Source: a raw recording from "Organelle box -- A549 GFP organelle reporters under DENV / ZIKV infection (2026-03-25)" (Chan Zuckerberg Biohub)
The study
Live A549 human lung adenocarcinoma cells, each well carrying one GFP-tagged organelle marker (NPM1, H2BC21, ACTB, SLC3A2 or G3BP1), were imaged in 3D every 6 h on a spinning-disk confocal under four conditions: two uninfected wells, dengue virus and Zika virus.

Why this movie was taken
It is one of 9 fields from dengue well C4 with the SLC3A2 marker, part of a systematic collection and not chosen for any event. Zika (well D4) and uninfected (A4, B4) movies share its layout and fixed contrast. Left: SLC3A2-GFP, marking plasma membrane, as a maximum projection that may not span the whole cell depth (gamma 0.7; brightest parts can saturate). Right: label-free phase, one plane, reconstructed from brightfield. Four frames at 0, 6, 12 and 18 h after the first frame; filming began a few hours after virus was added, exact delay and dose not given. Scale 0.353 µm per pixel. No channel reports which cells are infected. Cells can move, divide or detach unseen between frames. Bleaching, drift and focus are uncorrected, and fields of one well may overlap.

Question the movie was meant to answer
Do the plasma-membrane marker, cell shape or cell number change over 18 h in a dengue-exposed well, and does any change differ from that in uninfected or Zika wells?

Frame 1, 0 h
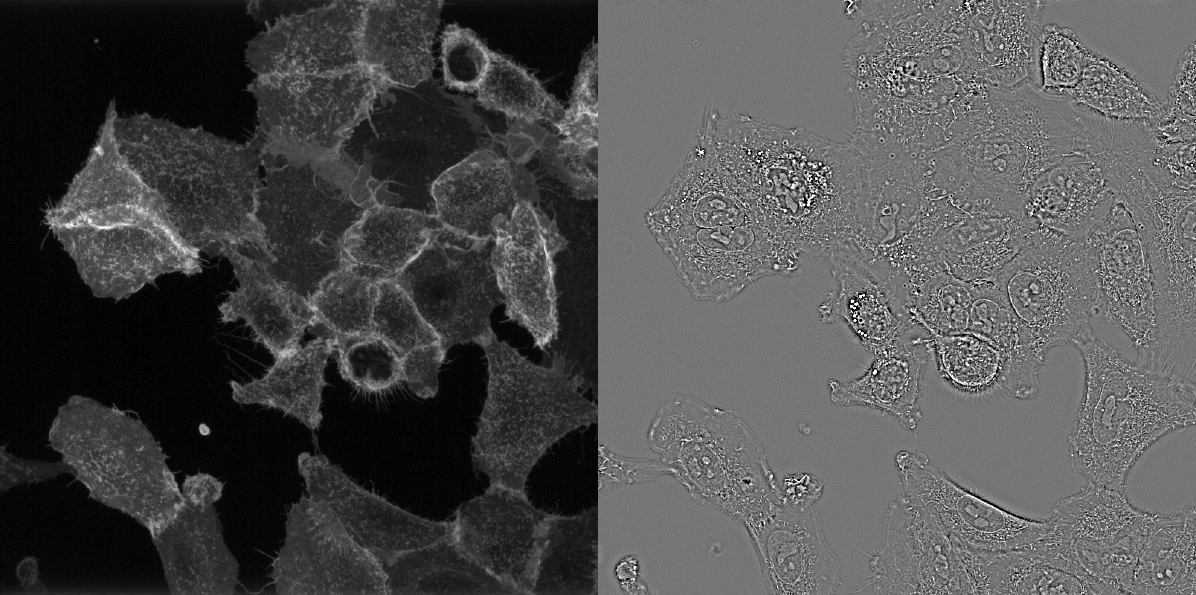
These A549 lung epithelial cells carry GFP on SLC3A2 (CD98hc), the membrane glycoprotein that pairs with light chains such as LAT1 to bring amino acids in and that, in other work, also supports β1-integrin signalling. Dengue typically enters by endocytosis, replicates on remodelled ER membranes and leaves by secretion, so any change at the surface would probably be indirect: altered protein synthesis or trafficking, weakened adhesion, or death. The movie asks whether such changes emerge in an exposed well; it cannot show which cells are infected.

For now the population looks largely healthy. Most cells are spread and adherent, joined in islands with open substrate between them, and the phase image shows intact nuclei with prominent nucleoli. SLC3A2 outlines cell contacts, where two upright membranes add their signal, and marks speckles and short ridges across the surface, probably microvilli and small folds. Thin fibres trail from free edges, suggesting recent retraction. Marker level varies between neighbours, probably reflecting both expression and cell height.

Two cells have rounded up; the one in the central cluster bristles with fibres, and its dark middle probably means the projection misses its top. Mitosis or early detachment could explain either. A small, lumpy body beside a lower cell may be a dying cell. Without controls, none of this can be assigned to dengue.

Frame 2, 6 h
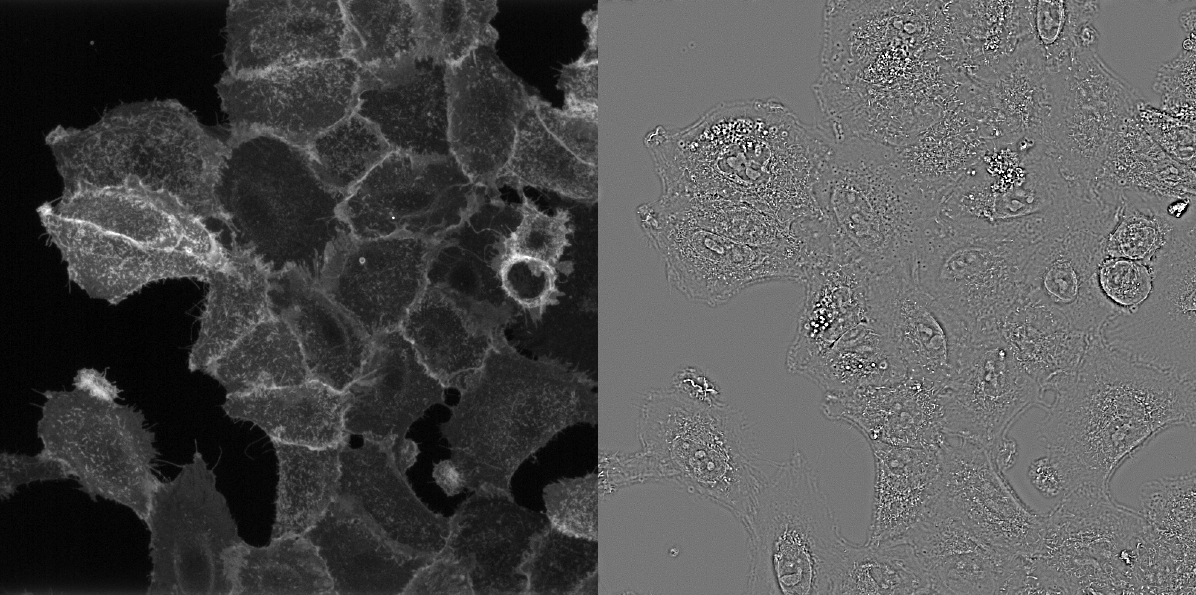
The cells are spreading and knitting their islands together, the opposite of what widespread virus-induced detachment would produce: SLC3A2-marked membrane covers about 74% of the field, up from 62%. The central island has advanced into the open substrate and now meets the lower one along SLC3A2-lined contacts. The bright left-hand cells also now touch the central group. Actin-driven protrusion and junction formation probably drive this. Division may contribute, though six-hour gaps and cell movement prevent a reliable count.

Spread cells now occupy the sites of both earlier rounded cells, which fits mitosis followed by re-spreading better than death, though unseen detachment remains possible. On the right, where one elongated, brightly marked cell lay, two compact, equally bright cells now abut, one still domed and the other spiky. They are probably sisters just after division, although a rounded cell beside a retracting neighbour could look the same. Lumpy, crinkled bodies at the lower cells' edges may be ruffled membrane, debris or dying cells.

SLC3A2 remains at contacts and in surface speckles, with no obvious internal build-up. Delivery to the membrane therefore looks broadly intact, but early infection cannot be excluded.

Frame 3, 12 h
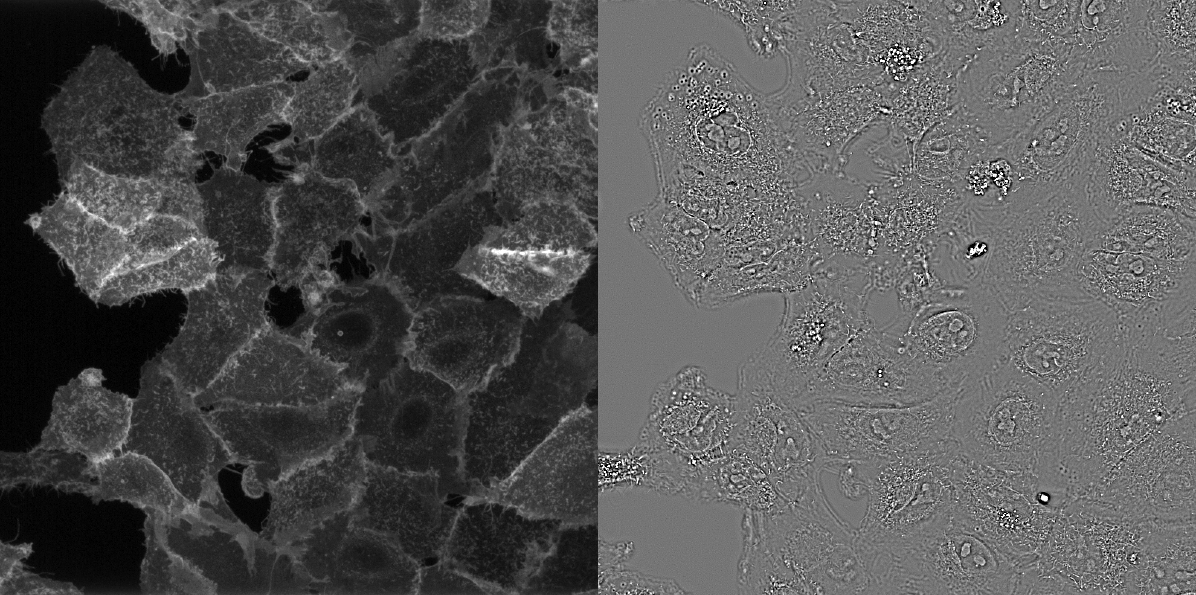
The monolayer is still extending at its lower edge while pulling apart higher up; cells now cover about 85% of the field. The pointed lower cell's former gap is filled by spread cells joined along SLC3A2-lined contacts, so adhesion and migration still work. In the upper-central sheet, new holes of up to about 110 µm² have opened, crossed by strands and fringed with fibres, as expected when cells contract while still attached. Lumpy membrane beside one hole may be a blebbing, dying cell; ordinary tension between moving cells could also open the gaps, and neither cause points specifically to dengue.

Cells are probably also dividing. The bright left-hand group, two main cells six hours ago, now contains about four, all strongly marked, which fits both having divided better than immigration by equally bright strangers. Where the round cell and its spiky neighbour stood, two spread cells share a straight, bright contact, as sisters would, which argues against death there.

SLC3A2 remains on contacts and surface ridges. More flat cells show a dark nucleus, one with a faint halo that could be a secretory pool, but focus or projection depth could produce the same pattern.

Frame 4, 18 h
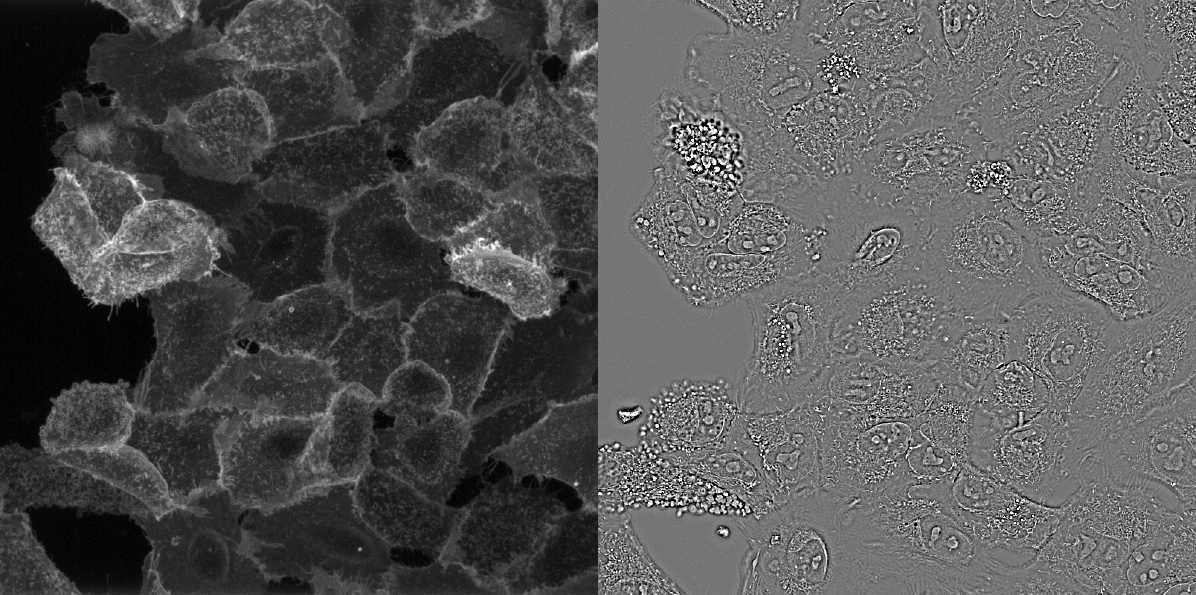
The sheet has repaired its upper-central holes: SLC3A2-lined cells now meet across most of that area, so those gaps look like transient tension or a local loss that neighbours filled, not the start of widespread detachment. Smaller, fibre-crossed gaps have opened lower right, showing that contacts are still turning over.

Near the centre, two compact cells now occupy the site of one flat cell. A refractile rod about 4 µm long lies between them and resembles a midbody, so they are probably daughters finishing cytokinesis. The bright pair on the right has lost its straight contact for a ragged one, with the lower cell more compact, perhaps contracting or sliding over its partner.

At the upper-left edge, the broad, droplet-rich cell has given way to a dense, granular mass with a starburst of SLC3A2 about three times brighter than the spread cell had been, among thin membrane remnants. It has probably retracted and may be dying. Two lower-left cells are studded with spheres about 1–3 µm across, outlined by SLC3A2 and bulging past the cell edge: these are surface blebs, not lipid stores. Blebbing follows cortical contraction and can reverse, so it need not mean death, and uninfected cells in this experiment bleb alike.

SLC3A2 otherwise stays at the surface, with local damage in a largely adherent sheet.

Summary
SLC3A2 is the glycoprotein chain that carries amino-acid transporters such as LAT1 to the plasma membrane, so its GFP tag reports where surface membrane and its cargo sit. At 0 h the A549 cells form separate islands, with SLC3A2 on contacts, surface speckles and trailing fibres; two cells are rounded. By 6 h the cells have spread and joined their islands, and spread cells occupy both rounded sites, which favours mitosis over death. At 12 h the sheet covers more substrate and a bright pair at the left has become about four cells, probably by division, but holes crossed by strands open in the upper-central part, probably where contracting cells remain attached. By 18 h cells have closed most of that area, while smaller gaps appear lower right, and a midbody-like rod joins two compact cells near the centre. Protrusion, adhesion, junction formation and probably division therefore keep working. One droplet-rich cell at the left edge has apparently collapsed by 18 h, and two lower-left cells are covered in SLC3A2-lined blebs. SLC3A2 stays mainly at the surface, so its delivery or retention shows no obvious failure.

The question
The movie answers partly. Within this field, SLC3A2 keeps its surface pattern, and its median level over cell-covered area changes little (about 5% lower at 18 h), though cell height and bleaching affect that value. Cell shape changes: islands merge, holes open at 12 h and largely close by 18 h, and isolated blebbing and collapse appear at 18 h. Covered area rises from 62 to 74, 85 and 88%. Cell number probably rises, but division and immigration cannot be fully separated and losses may go unseen. No widespread detachment occurs.

The other wells show no clear dengue-specific change of shape or cover. Cover rose from 47 to 89%, 42 to 68% and 63 to 91% in three uninfected fields, 59 to 79% in a second dengue field and 78 to 99% in one Zika field. Rounded cells and retraction fibres occur in uninfected and Zika fields too, and uninfected fields also show fibre-crossed gaps, blebbing cells and a granular, blebbed body. Median SLC3A2 rose 13–35% in the uninfected fields and 18% in the Zika field but stayed within about 5% in both dengue fields. That is a hint only: density differed between fields, fields of one well are not independent, there is a single dengue well, and infected cells are unmarked. In other work, A549 cells given a high dengue dose showed eIF2α phosphorylation, a stress signal that can restrain translation, by 24 h [PMC2045667], so this window may close before strong effects.

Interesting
1. A droplet-rich cell beside the bright left group seems traceable from 0 to 12 h, and a dense granular mass with an SLC3A2 starburst lies near its site at 18 h. It may have retracted and begun to die. Confidence is moderate for the link, low for cause. Test with lipid dyes, a death reporter, faster imaging and later staining for dengue antigen.

2. The left group stays brighter in SLC3A2 than its neighbours, rising from about twice to three times the field median as two cells become about four by 12 h. Expression may be inherited within a clone, though taller cells would also look brighter. Confidence is high for persistence, moderate for division, low for inheritance. Test with lineage tracking and volume-normalised fluorescence.

3. Lower-left cells bleb at 18 h, as uninfected cells do. In another dengue field a cell blebbed at 6 h, and a smooth, spread cell held its place at 12 h, so blebbing is probably reversible, perhaps tied to division or re-spreading. Confidence is high for blebs, low for cause. Test with minute-scale 3D imaging of SLC3A2 and actin plus a death reporter.

